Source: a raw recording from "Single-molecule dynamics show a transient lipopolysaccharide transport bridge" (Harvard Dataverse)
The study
The authors follow single dye-labelled subunits (LptA, B, C, D or E) of the machinery that carries LPS from the inner to the outer membrane. The bacteria are inferred to be live Escherichia coli.

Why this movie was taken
It is one recording from an arabinose series (labels 0, 1, 5, 15, 30; concentrations unknown) inducing LptC(G153R), a mutant with disrupted binding to LptA; this one is dose 1. Labelled LptC, the inner-membrane-anchored subunit, is yellow to white (tag and dye unknown). Blue is one inverted phase-contrast still of the cell bodies, taken about 24 s before the movie and repeated in every frame, so it cannot show change and may be offset. TIRF lights only the coverslip side of each cell. 150 frames, 0.10 s apart, 0 to 15.2 s, the start of a 51 s recording; no stimulus is recorded. Spot-rich 30.7 µm crop, 0.080 µm per pixel, smoothed, background subtracted, fixed contrast, no bleach or drift correction. Spots can vanish by bleaching, blinking or leaving the lit zone; some may be dye on the glass. Brightness and spot counts cannot be compared between movies.

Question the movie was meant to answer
How do single labelled LptC molecules move or stay put in cells induced to make LptC(G153R) at this dose?

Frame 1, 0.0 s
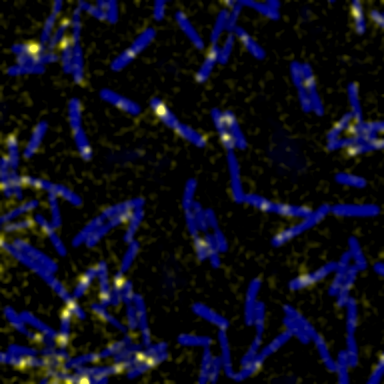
The cells are rod-shaped bacteria, probably *E. coli*, whose outer membrane depends on a steady supply of LPS from the inner membrane. From other work, LptB2FG uses ATP to extract LPS and passes it to LptC, which is anchored by one transmembrane helix and has a periplasmic domain that hands LPS to LptA. LptA joins LptC to LptD/E in the outer membrane, forming a bridge. G153R weakens the LptC-LptA contact, so the recording asks whether LptC stays tethered or wanders in the inner membrane when this mutant is made. Whether the labelled copies are themselves the mutant is not stated.

At the start, labelled LptC is sparse: many cells show only one or a few spots, along their sides or near their ends, and some show none in the lit zone. Compact spots, such as the bright one near one end of an isolated cell, fit molecules that moved little during the exposure, but one frame cannot establish tethering. Fainter, spread-out signal along other cells could be moving or out-of-focus LptC. The brightest spots, including those among the crowded cells, may hold several molecules or be dye on the glass. Successive positions will separate bridge-like confinement from membrane diffusion.

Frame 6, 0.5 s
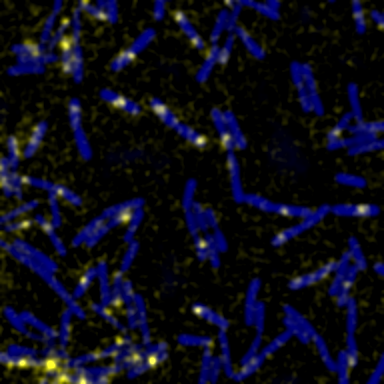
Labelled LptC already shows two kinds of behaviour. In a few cells it holds its place: the spot near the tip of the paired, wedge-shaped cells stays within roughly a spot width throughout, as does one partway along the long chain of cells. This fits LptC held in a bridge to the outer membrane, though half a second cannot exclude slow diffusion or dye on the glass.

Elsewhere the signal is short-lived or shifts. The horizontal cell at the chain's end, dark at first, gains a spot that moves along it, as expected of untethered LptC in the inner membrane. In one upright cell, signal fades at one end and appears about 4 µm away at the other within 0.3 s, too far for ordinary membrane diffusion, so these are probably different molecules.

The bright spot in the isolated cell weakens and spreads nearly in place, and a second appears at the far pole. Bleaching, blinking or diffusion around the cell and out of the lit zone could explain such losses and arrivals.

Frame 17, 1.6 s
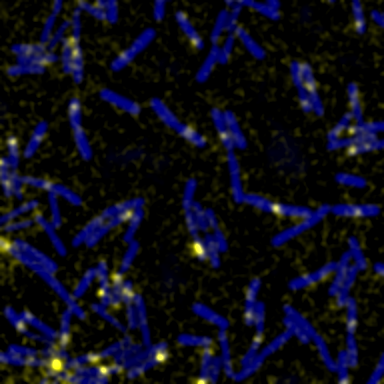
LptC shows two paces here: a few molecules barely move while others wander or are replaced. The stillest sits in the chain's uppermost pair, within about 0.1 µm until 1.2 s, before shifting about 0.3 µm; another in a lone upper cell keeps equally still until 1.3 s. Both fit tethering, or dye on the glass. At the lower side of the central cluster LptC is visible throughout within about 0.5 µm and brightens at the end, as if a second copy joined. The very bright spot among the crowded cells also persists, but could be an aggregate.

Other holds loosen. The spot in the wedge-shaped pair drifts inward by about 0.7 µm, is lost around 1.2 s and reappears nearer the tip, while the chain spot flickers and shifts by a similar distance, fitting slow diffusion or successive molecules. In the isolated pair of end-to-end cells, the far-pole signal shifts inward by about 1 µm as the original spot disappears. In the neighbouring cell, LptC holds until 1.0 s, but a second spot about 0.9 µm away accompanies it from 0.9 s, so the signal farther along at 1.4 s need not be one molecule leaving a bridge.

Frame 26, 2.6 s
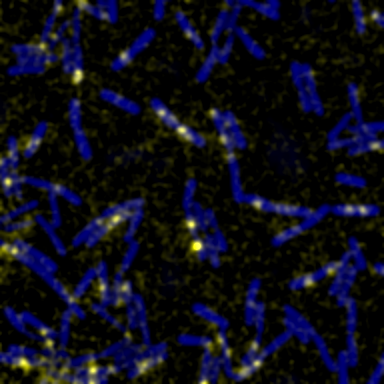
Most labelled LptC remains exchangeable or mobile, with brief pauses and little lasting confinement. The clearest exception is still the central cluster, where one bright site persists through this second within a few tenths of a micrometre, joined from 2.4 s by a second spot about 1.7 µm away. A membrane protein diffusing freely would probably have strayed farther, so this fits tethering, though several molecules or dye on the glass could look the same.

In the wedge-shaped pair, signal occupies two sites about 1.8 µm apart, alone or together: at least two molecules, so some apparent jumps are probably exchanges. Shorter holds occur where two cells cross near the crowded group, about 0.4 s before fading, and at one upright cell's end from 2.2 s on. Transient binding or slow diffusion ended by bleaching could each explain the first. Along the chain, LptC keeps occupying its earlier cell to 2.6 s while new signal appears from 2.4 s in the next cell, beyond the constriction between them, so this is a separate molecule.

The very bright spot among the crowded cells dims and spreads from 1.9 s and is gone by 2.6 s, so it was not a lasting deposit.

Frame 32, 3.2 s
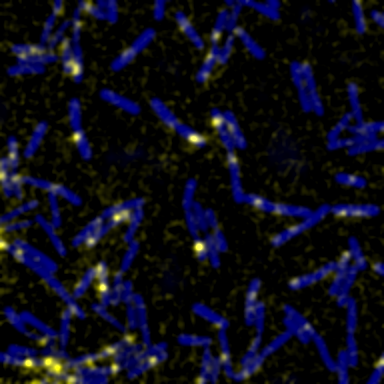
LptC(G153R)-induced cells still show both behaviours side by side, and several labelled LptC molecules now hold for half a second or more while others come and go. In the central cluster, the long-lived site persists within about 0.3 µm, strengthening its case for confinement. A companion about 1.6 µm away holds until 3.0 s and is lost by 3.2 s; bleaching, unbinding or exit from the lit zone could end it.

The V-shaped pair near the crowded cells supplies new candidates: LptC occupies two sites on one arm, about 1.6 µm apart, each returning near the same place. This fits bridge-bound LptC, or simply slow diffusion.

Elsewhere LptC travels or exchanges. In the isolated end-to-end pair beside the chain's top, signal lies about 1 µm nearer one pole by 2.9 s than it did at 2.5 s, then stays there. Three spots are present together at 2.6 s, one of them already on the pole side, so this is probably one copy outlasting others and need not be a molecule that diffused and was captured. Near the V, several spots appear together and vanish by 3.0 s, probably mobile copies.

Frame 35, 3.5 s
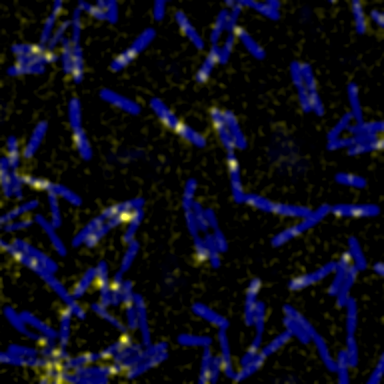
The best case for tethered LptC weakens here. In the central cluster, LptC leaves its long-lived site: by 3.3 s the signal has shifted about 0.6 µm, then it dims and spreads near the new position. A molecule released from a bridge could do this, but so could slow diffusion or one copy bleaching beside another. Bound dye on the glass is now less likely.

The V's two sites fail similarly, dark at 3.4 s with only the inner one refilled near its old place at 3.5 s, so the earlier "returning" sites may be chance exchanges.

Better holds now are the lower LptC spot in the wedge-shaped pair, within about 0.2 µm for 0.3 s, and one in the chain's upper cell, within about 0.5 µm.

In the isolated end-to-end pair, LptC in the half nearer the chain is lost after 3.3 s, while signal already present in the other half, across the constriction and over 2 µm away, persists to 3.5 s. These are separate molecules, so nothing jumped between them.

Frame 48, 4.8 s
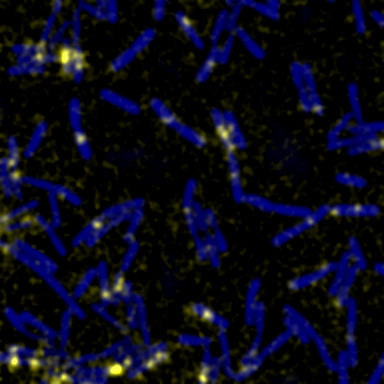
LptC(G153R)-induced cells mostly show brief holds that end within about a second. The lower side of the central cluster is the exception: some LptC is present there in every frame until 4.7 s, fading at 4.8 s. It is not one still molecule, because two spots about 1.1 µm apart are resolved at 3.8 s and only the inner one remains at 3.9 s, so recapture, blinking or exchange probably keeps the place filled.

The lower spot in the arched, wedge-shaped pair stays within about 0.3 µm until 4.1 s, and LptC at the upper edge of the crowded cells within about 0.5 µm until 4.4 s. In the long pair beside the V, two LptC spots about 1.4 µm apart both creep roughly 0.5 µm by 3.9 s and are lost by 4.2 s. These fit temporary tethering less well than slow diffusion ended by bleaching.

By 3.9 s two spots about 1.1 µm apart flank the arch's tip, but one lies in the arched pair and the other in the short cell hanging from it, so they cannot have come from one patch within a single membrane.

In the lone upright pair, LptC is lost by 3.7 s and is back near its former position from 4.4 to 4.8 s; blinking or a new arrival could do this.

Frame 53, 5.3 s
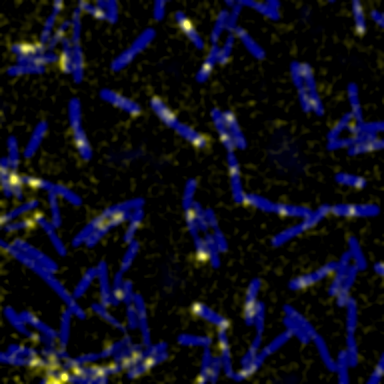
LptC settles again at a site it has used before: at the lower side of the central cluster, signal strengthens from 4.9 s and stays within about 0.4 µm through 5.3 s. Repeated occupancy there could mean local recapture by bridges, but a cell end also limits how far a diffusing membrane protein can go, so geometry alone might explain it. A second LptC spot appears about 3.5 µm away, at the cluster's upper side, and holds from 5.0 s.

Two lone cells give cleaner cases. In the short cell near the top, LptC brightens and keeps within about 0.4 µm for the whole interval. In a cell dark at 4.8 s, LptC appears at one pole by 4.9 s and stays there, dimming by 5.3 s as fainter signal spreads toward mid-cell. Half a second still cannot separate tethering from slow diffusion.

Mobility continues alongside. Among the crowded cells, the brightest spot stretches, resolves into two about 1.2 µm apart at 5.0 s, then disperses, fitting several mobile copies.

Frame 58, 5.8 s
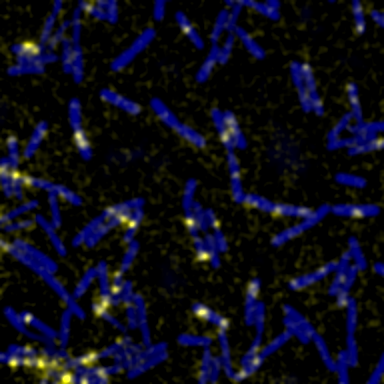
LptC now supplies its most persistent recent holds, though some creep. At the lower side of the central cluster it stays within about 0.3 µm throughout, extending that occupancy to 0.9 s and strengthening the case for confinement, by bridge binding or by the cell end. The upper-side LptC slides about 0.6 µm along its cell, mostly after 5.6 s, so it looks like slow diffusion rather than a fixed bridge. A third spot appears across the cluster at 5.5 s and shifts similarly.

Other holds end. In the pair of end-to-end cells just above the cluster, LptC keeps within about 0.2 µm until 5.6 s, fades and is gone by 5.8 s; in the short top cell it dims nearly in place. Loss without visible travel fits bleaching, though release followed by fast diffusion could look alike.

In the thin crossing cells below the arched pair, an apparent 1.1 µm jump at 5.4 s is ambiguous, since both sites are occupied by 5.6 s, showing at least two molecules.

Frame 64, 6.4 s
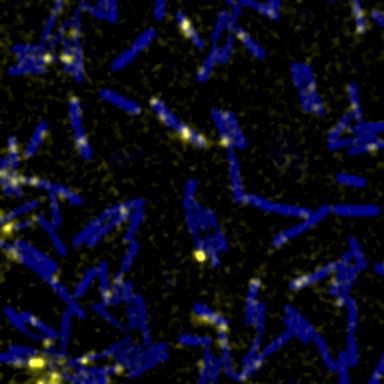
LptC holds away from a cell end in the isolated end-to-end pair. The pair is dark at 5.8 s; LptC appears by 5.9 s and stays within about 0.3 µm to 6.4 s, roughly 0.9 µm from the constriction between the cells and farther from the outer pole. Pole geometry is therefore an unlikely explanation, though slow diffusion within one daughter-sized compartment or repeated exchange could look the same. At the central cluster's lower site, occupancy reaches 1.5 s within a similar range, while the upper-side LptC is lost by 6.2 s.

At the arch's tip, one LptC spot holds almost still until 6.2 s in the short hanging cell. In the arched pair beside it, signal appears about 0.5 µm farther off, on the neighbouring parallel cell, by 6.1 s, but the first site is still occupied then. The widening gap is thus a second molecule lighting up in another cell, and no single LptC is seen to travel.

In the short top cell, LptC brightens again near its former place, so its earlier dimming was probably not simple bleaching; blinking or a new arrival fits.

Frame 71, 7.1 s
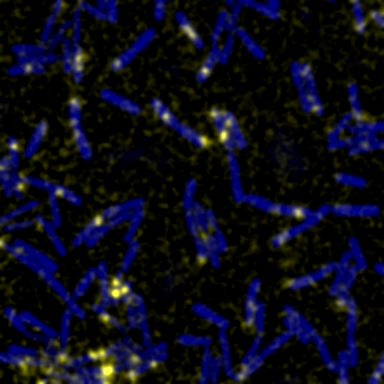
Two long-held LptC sites lose their signal, while a new group holds. In the isolated end-to-end pair, LptC stays within about 0.4 µm until 6.9 s, a hold of roughly 1 s. It is almost gone by 7.0 s, and at 7.1 s brighter signal lies 1.4 µm away toward the pole and about 2.2 µm away in the other cell. Both places already carried faint signal while the held spot was bright, so those are other molecules, and release and bleaching remain open. At the central cluster's lower site, LptC persists to 7.0 s, making 2.1 s, then dims sharply; its earlier dip and recovery near 6.6 s suggest blinking or exchange.

In the stacked cells below the arched pair, LptC accumulates from 6.5 s into three spots under 1 µm apart. One keeps within 0.2 µm for 0.5 s. Neighbouring bridges would do this, but dye on the glass could too.

In the arched pair, LptC seems to shift nearly 2 µm between 6.6 and 6.9 s. At 6.8 s, however, two bright spots about 1.3 µm apart are present together and only the farther one survives, so one molecule was lost and another stayed.

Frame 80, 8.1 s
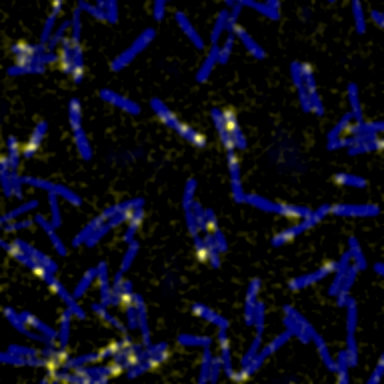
LptC now holds at paired sites within adjoining or single cells. In the isolated end-to-end pair, the signals that flanked the vacated site both persist, one in each cell. The polar one stays within about 0.5 µm to 8.1 s despite dimming at 7.4 s; a faint fixed point at that pole, probably dye or a detector artefact, adds a little to its apparent steadiness. The other is still present at 8.1 s, although dim at 8.0 s. From 7.9 s a third spot appears just past the constriction in the polar cell, so this is an arrival and neither held molecule had to move. The long side-by-side cells beside the V also keep two sites, about 2.7 µm apart, each within 0.5 µm, though one fades and recovers. Bridge binding fits, but so do slow diffusion and exchange.

At the central cluster's lower site, LptC is nearly absent at 7.3 to 7.4 s, then returns by 7.5 s and strengthens, consistent with recapture, a new arrival or blinking.

The three-spot group below the arched pair dims progressively. One member may creep about 0.7 µm and brighten by 8.1 s, which argues against all three being dye on the glass. In the arched pair, LptC disappears, then new signal appears at the bend by 8.0 s, probably another molecule.

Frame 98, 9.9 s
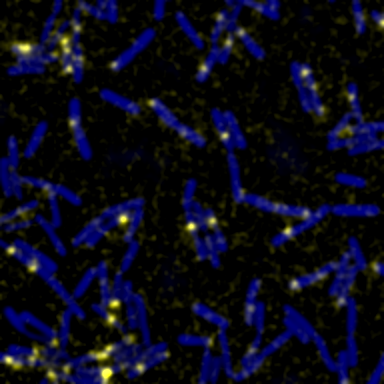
LptC shows its clearest slow travel so far. In the thin cell below the stacked cells a spot creeps steadily by about 1 µm from 8.1 to 9.3 s, then stays within about 0.2 µm of its new place to 9.9 s. Slow diffusion followed by capture would do this; so would a slowed molecule near the cell's end. In the arched pair, a bright spot is established by 8.7 s and stays within about 0.5 µm to 9.9 s, though it flickers and stretches at 9.6 s, which suits slow diffusion of more than one copy.

Earlier holds end. The central cluster's lower site keeps LptC to 8.8 s, a stay of 1.3 s, and fades out by 9.3 s. In the isolated end-to-end pair, LptC is spread along the cells by 8.4 s, then nearly vanishes, as expected if it was released to diffuse or bleached. In the stacked cells the bright LptC is lost by 9.0 s while spots appear nearly 2 µm away and keep rearranging.

One dim spot in the triangle of crossing cells keeps within about 0.1 µm throughout, but it lies in the gap between cells, so it is probably dye on the glass and shows what true immobility looks like.

In the side-by-side cells beside the V, both sites empty, then refill within about 0.7 µm of their former places by 9.9 s, by recapture or chance arrival.

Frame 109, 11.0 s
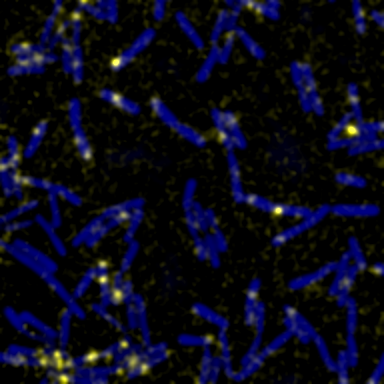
LptC keeps its place in the arched pair with visible wandering: signal stays within about 0.6 µm from 8.7 to 11.0 s, bright until 10.3 s, weakening and straying until 10.8 s, then bright again at 10.9 s. The rebound argues against simple stepwise bleaching of a fixed group, and the wander is two to four times that of the spot fixed between the crossing cells. Slow diffusion, refilling or several copies explain it better than one rigid bridge. A companion about 1.4 µm away, on the parallel cell, is visible from 10.0 to 10.3 s.

In the central cluster, LptC on the flank away from the arched pair keeps within about 0.2 µm until 10.6 s, while a site on the facing flank empties by 10.3 s and refills nearby. Both are largely lost by 11.0 s. The side-by-side cells beside the V lose their last spot between 10.4 and 10.6 s without visible travel, as bleaching would predict.

In a lone upper cell, LptC moves about 0.6 µm toward the pole from 10.3 s, then stays within 0.1 µm and brightens. Capture is possible, and such stillness is hard to explain by the pole alone.

Mobile copies persist: the stacked cells lose most spots by 10.6 s and regain several by 11.0 s.

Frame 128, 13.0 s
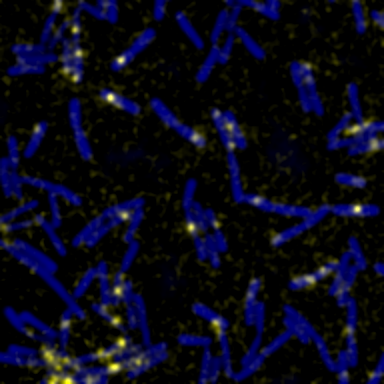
LptC's clearest hold now is at the pole of the lone upper cell, where it stays within about 0.2 µm until 12.2 s. A second spot about 0.8 µm farther in is present alongside it from 12.0 s and replaces it, so the apparent straying is another molecule. A hold this tight is more than pole geometry requires, and capture is plausible, though dye on the glass could look alike.

On the central cluster's flank facing the arched pair, LptC is established by 11.6 s, flickers out near 11.9 s, stays within about 0.5 µm to 12.6 s, then shifts by about 0.5 µm, fitting slow diffusion or exchange. Among the stacked cells LptC stays within about 0.5 µm from 11.0 to 12.0 s, at times as two spots. In the thin cell below, LptC arrives by 12.0 s, dims by 12.5 s and is bright again by 12.8 s within about 0.6 µm, so blinking or new arrivals fit better than steady bleaching.

In the arched pair, signal brightens sharply at 11.3 s, splits into two spots about 0.9 µm apart by 11.6 s, then disperses, fitting mobile copies that briefly overlapped. LptC is back near its 11.0 s place at 13.0 s.

In the lone cell beside the end-to-end pair, LptC appears near one pole by 12.4 s and advances about 0.6 µm inward by 13.0 s, as untethered LptC should.

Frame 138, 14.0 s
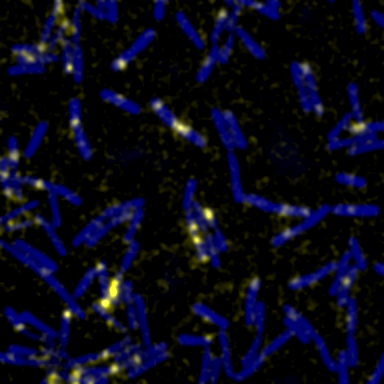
LptC crowds into the stacked cells below the arched pair, with holds nearby that last about half a second. Among the stacked cells, signal about 1 µm from its 13.0 s place appears by 13.2 s and stays within about 0.3 µm to 13.6 s, joined by a second spot from 13.5 s. By 14.0 s both give way to a much brighter, elongated patch with another spot beside it, so several copies are present. Such a rapid rise fits converging or newly visible mobile LptC better than gradual recruitment to bridges.

In the arched pair, LptC stays within about 0.4 µm from 13.2 to 13.8 s and is almost gone at 14.0 s, while a companion about 1 µm away, on the parallel cell, is clear at 13.5 s. On the central cluster's facing flank, LptC holds within about 0.5 µm to 14.0 s while new spots appear from 13.7 s farther along the cell, at its end and on the opposite flank. These are arrivals, since the original site stays occupied.

In the lone cell beside the end-to-end pair, LptC finishes its advance at about 13.1 s and then pauses within about 0.6 µm, dimming by 14.0 s, which capture or slow diffusion could explain. In the lone upper cell, the pole site empties and refills about 0.3 µm away, favouring exchange or blinking.

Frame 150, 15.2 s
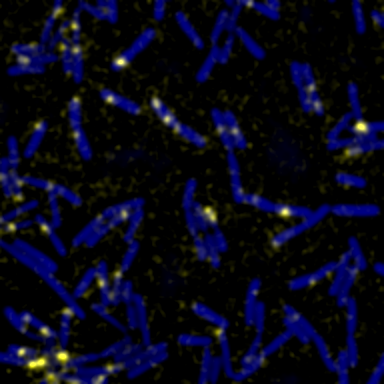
LptC(G153R)-induced cells end this stretch as they began, with brief LptC holds amid rapid turnover. Among the stacked cells, the bright patch breaks up within 0.2 s into weaker spots, is almost gone by 14.8 s and returns faintly by 15.2 s, as expected if mobile LptC had briefly converged. In the thin cell beneath, LptC keeps within about 0.5 µm until 14.7 s, then is lost.

Two sites hold throughout. On the central cluster's flank away from the arched pair, LptC stays within about 0.2 µm for 1.2 s, with a second spot beside it from 15.0 s, while neighbours on the opposite side rearrange and mostly vanish by 14.8 s, so local confinement is plausible. At the lone upper cell's pole LptC holds almost as well, dimming at 15.0 s and brightening again by 15.2 s; capture, blinking or polar geometry all remain possible. In the lone cell beside the end-to-end pair, the paused LptC brightens again at 14.3 s and is lost by 14.7 s.

In the arched pair, signal alternates between sites about 1.4 µm apart, but both are occupied at 14.7 to 14.9 s, so at least two molecules are involved. Whether G153R shortens these holds needs comparison across doses.

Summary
LPS is extracted from the inner membrane by LptB2FG and passed through LptC to an LptA bridge that reaches the outer membrane. LptC should therefore be held still while bridged and diffuse in the inner membrane when free; G153R weakens its grip on LptA. Labelled LptC was sparse and turned over quickly throughout. Most holds lasted under about a second, as in the crossing cells near the crowded group (0.4 s). A few lasted longer. The longest occupied the central cluster's lower side (0.0 to 3.2 s, again 5.0 to 7.0 s) and the arched pair (8.7 to 11.0 s), but these wandered by several tenths of a micrometre. The stillest stayed within 0.1 to 0.2 µm for over a second: the chain's uppermost pair (0.0 to 1.2 s), the lone upper cell (0.0 to 1.3, 10.6 to 12.2 and 13.7 to 15.2 s) and the cluster's flank away from the arch (14.0 to 15.2 s). Mobile LptC appeared alongside them: one spot crept about 1 µm in the thin cell (8.1 to 9.3 s), and one advanced about 1 µm in the lone cell beside the end-to-end pair (12.4 to 13.1 s) before pausing. Bright patches split or dispersed at 5.0, 11.6 and after 14.0 s, fitting mobile copies that briefly overlapped.

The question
Partly. In these cells labelled LptC is mixed: a minority is nearly immobile for 1 to 2 s, some wanders slowly within about 0.5 µm, and much shifts, spreads or exchanges sooner. The best evidence for holding is the set of stillest sites, whose scatter (about 0.03 to 0.08 µm) matches that of a spot fixed between cells, probably dye on the glass (0.05 µm). The best evidence for movement is 8.1 to 9.3 s and 12.4 to 13.1 s. The movie does not show that holds are bridges: dye on the glass, polar geometry, exchange and bleaching all remain possible. Many apparent jumps, including those at 3.5, 6.1 and 6.8 s, involved two molecules. It cannot show that G153R caused the mobility, because the labelled copy's identity is unstated. Single uninduced and dose-15 recordings contain more holds over 2 s than this one, with no steady trend and with fixed spots that may be glass-bound dye. Tracking of many cells per dose is needed.

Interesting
1. LptC repeatedly occupies the same neighbourhoods. In the arched pair and along the chain, spots lie within roughly 1 µm of one another at 0.0, 3.2, 5.8, 9.9 and 15.2 s. Lasting bridge sites could recapture LptC, but small cells and chance also return it; confidence is low. Test: compare revisits with simulated diffusion in each cell outline, and co-image LptD.

2. LptC signal over the cells falls only about 15% in 15.2 s, although single spots often vanish within a second. Blinking or copies arriving from the unlit side probably refill the lit zone, so disappearance is a poor measure of unbinding. Confidence is moderate. Test: vary laser power and frame interval, and measure dye lifetimes in fixed cells.

3. Cells differ: the crowded group stays rich in LptC, while some lone cells, such as the short one above the chain's end, are often dark. Uneven expression or labelling could explain this, but so could overlap and illumination; confidence is low. Test: total-protein imaging of separated cells with an induction reporter.

